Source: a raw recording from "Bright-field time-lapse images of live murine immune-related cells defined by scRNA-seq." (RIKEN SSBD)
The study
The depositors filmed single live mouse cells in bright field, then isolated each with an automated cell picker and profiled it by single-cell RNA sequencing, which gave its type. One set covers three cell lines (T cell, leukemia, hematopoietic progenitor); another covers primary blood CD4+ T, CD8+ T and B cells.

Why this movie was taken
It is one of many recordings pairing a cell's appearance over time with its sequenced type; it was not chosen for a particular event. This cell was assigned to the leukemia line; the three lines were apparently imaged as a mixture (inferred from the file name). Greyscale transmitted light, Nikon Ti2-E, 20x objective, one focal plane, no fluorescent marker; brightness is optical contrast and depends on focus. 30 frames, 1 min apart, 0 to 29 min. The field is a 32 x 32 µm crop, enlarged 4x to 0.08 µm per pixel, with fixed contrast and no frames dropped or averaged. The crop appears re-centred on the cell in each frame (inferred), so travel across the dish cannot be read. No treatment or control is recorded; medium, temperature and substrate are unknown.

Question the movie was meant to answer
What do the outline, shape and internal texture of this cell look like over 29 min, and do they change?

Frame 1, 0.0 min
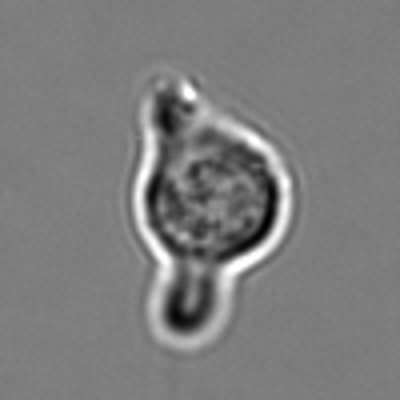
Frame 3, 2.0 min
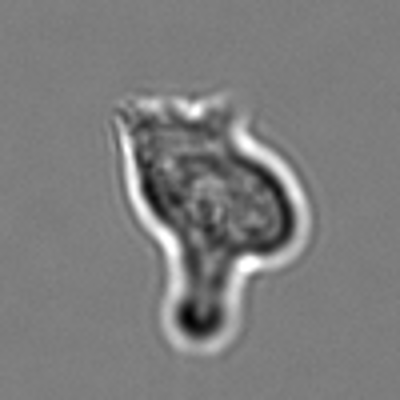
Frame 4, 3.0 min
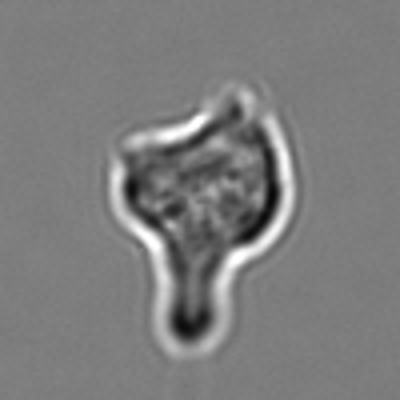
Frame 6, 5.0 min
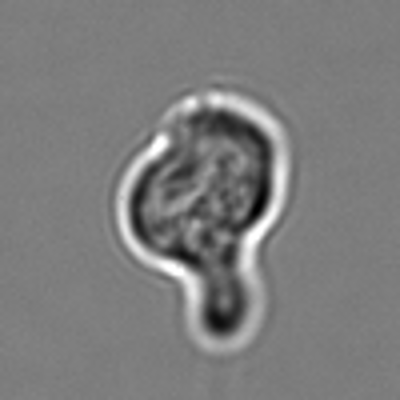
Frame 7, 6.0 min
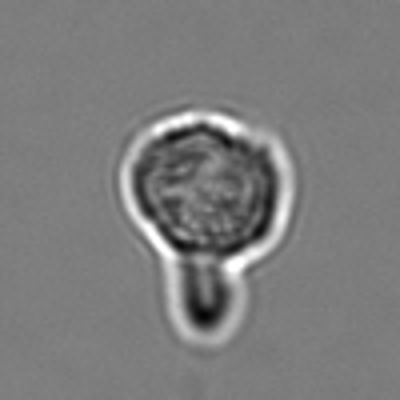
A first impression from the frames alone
A dark, blunt narrow tip at the same front corner precedes a large step each time the next minute is available (0, 12 and 24 min). Seen: compact dark tips with blurred edges stand at the same front corner at 0, 12 and 24 min. According to the notes, each is followed within one minute by a step of about 5, 7-8 and 9-10 µm. The notes linked only 12 and 24 min to steps; the 0-1 min step fits too. Thin, open or ragged tips at 9 and 26 min were not followed by comparable steps. The tip at 3 min preceded a small slip before a surge at 5 min, so it is a partial exception. A similar dark tip returns at 29 min, where the movie ends. Inference: one kind of protrusion may be a thick, gripping or pressure-filled pseudopod that the body pours into, while ruffles and thin tips grip poorly. The 12-min spacing of the first three is striking, but three events cannot establish a rhythm.

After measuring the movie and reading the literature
Long front tips before three big cell lurches
In one crawling mouse leukemia cell, each of its three longest front tips with a next frame was followed within a minute by a 5-9 µm advance, but two other lurches had no visible tip, and a fixed tip-length rule failed in all three other leukemia cells examined.

Tests that came out against or could not be run come first. A fixed rule, tip longer than 3 µm then step above 4 µm, fits 3 of 3 tips in this cell but 4 of 13, 0 of 3 and 1 of 12 in the other leukemia movies, no better than minutes without a tip. Grip, pressure and cause cannot be tested in one bright-field plane at one-minute steps.

The cell is polarised: a round body, a changing front and a narrow rear lobe trailing a faint, out-of-focus streak. The crop follows the cell, yet background speckle registers well enough to recover its travel, and independent halves agree, so re-centring did not produce the steps. Movement is intermittent: five forward steps exceed 4 µm in a minute, most minutes are near zero, and from 13 to 20 min the whole cell slips back about 11 µm.

The reader's three steps are right. After 0, 12 and 24 min the body advances 4.6, 7.5 and 9.1 µm, the tail equally. An automatic measure ranks these frames, with 29 min, as the four longest tips, all on one side. Even after allowing for choice of measure and number of frames, the association holds within this cell: p=0.007, or 0.03 when time order is kept.

The stronger claim fails. Darkness does not predict the step, nor does extension as a graded quantity. Dark fronts at 11, 17, 19, 20, 23, 25 and 26 min led to slips or to steps below 2 µm, and 2 of 5 large steps began from smooth fronts. The 12-min spacing is within chance.

Judged by each cell's own three longest tips, plate2_14 agrees (13.4, 9.7, 7.0 µm) and plate11_80 does not (-2.4, -0.5, +0.1 µm); together p=0.21. plate15_22 is nominally positive through one step but cannot be measured reliably. Two round cells were not testable.

The best reading is ordinary: some pseudopods are followed by the cell and others are withdrawn, as in the account of pseudopod walking and gliding in Dictyostelium. HL-60 pseudopods often project into the medium without touching the surface, which would fit the blurred tips (inference). Backward slips and the rear streak suggest weak attachment, so drift or a tether may add to some steps, and a stage jump is not excluded (inference).

The deposit has no paper and searches found no report of this pairing. What remains is a post-hoc association in one cell, with a partial match in a second.

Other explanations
1. Chance plus post-hoc choice of three events in one cell: about 25%. For: hold-out p=0.21 and failed fixed rule. Against: the automatic measure picks the same frames; selection-adjusted p=0.007 (circular 0.03) here and 0.016 (circular 0.03) in plate2_14.
2. Passive or tether-limited movement (fluid drift, tether stretch or release, or a stage jump), front shape incidental: about 10%. For: the whole cell slipped back about 11 µm from 13 to 20 min, tail included; a faint out-of-focus streak trails the rear here and in plate2_14, and late in plate11_80; a round progenitor cell travelled 188 µm almost straight. Against: drift alone would not place the longest tips before surges. No fixed neighbour is in view, so a stage jump is not excluded.
3. The reader's special class, dark gripping or pressure-filled tips that work where thin ones fail: about 3%. For: plate2_14 dark area vs body speed rho 0.43, p=0.02. Against: same movie, forward centroid step rho 0.30, p=0.12; no relation in the main movie, where dark fronts also stand before stalls and slips. The blurred tips lie out of the focal plane, which does not favour a grip on the dish (inference).
4. Registration, re-centring or enlargement artefact: below 2%.

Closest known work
Nearest: PMC3212573 (Van Haastert 2011), opened at passages. Same: pseudopods drive cell advance; speed is modelled from their frequency, size and the fraction that contribute to movement; weakly adherent mutants glide. Differs: Dictyostelium, many cells, no dark/thin class. Left as new: only one mouse leukemia cell, plus a partial match in a second, where the longest tips precede surges.
PMC5614560 (HL-60 lattice light sheet 2017), opened at passages: sheet and rosette pseudopods mostly project into medium without touching the coverslip; dispensable for 3D locomotion and linked to turning. Differs: no next-minute step test in those passages.
PMC9763939 (B-cell leukemia amoeboid migration 2022), opened at passages: polarised leukemic cells with uropods. Differs: human lines, confined, no tip-to-step test in those passages.
PMC2864235 (pseudopod skeletonization), opened at passages: scores pseudopod dynamics; Dictyostelium.
PMC4928115 (neutrophil tethers), opened at passages: tether breakage gives a forward microjump under high shear; relevant to rival 2 only.
PMC7425996 (adhesion and pseudopod lifetime), not opened, abstract only: relevant to the grip idea.

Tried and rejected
Fixed 3 µm threshold as a general rule: rejected in 3 of 3 other leukemia movies. In plate2_14 it works only above about 5.5 µm (3 of 3), a cut-off that differs from the main cell's and was read from the data. Darkness as predictor: not supported in the main movie. Graded extension: not significant. 12-min rhythm: not supported. Shape change mistaken for motion: rejected, since tail, centroid and body agree in the main movie. Raw-data handling: re-centring hides travel but cannot create it against the background, and the halves agree; bicubic enlargement adds no detail and measurements were made after reduction to 0.32 µm pixels; no frames were averaged or dropped, but 1-min sampling may hide tips between frames. Lag test in the main movie: 6.7 µm in the next minute, 1.9 before, -1.4 after. Classing tips by eye in plate2_14 was not blind and is not counted.

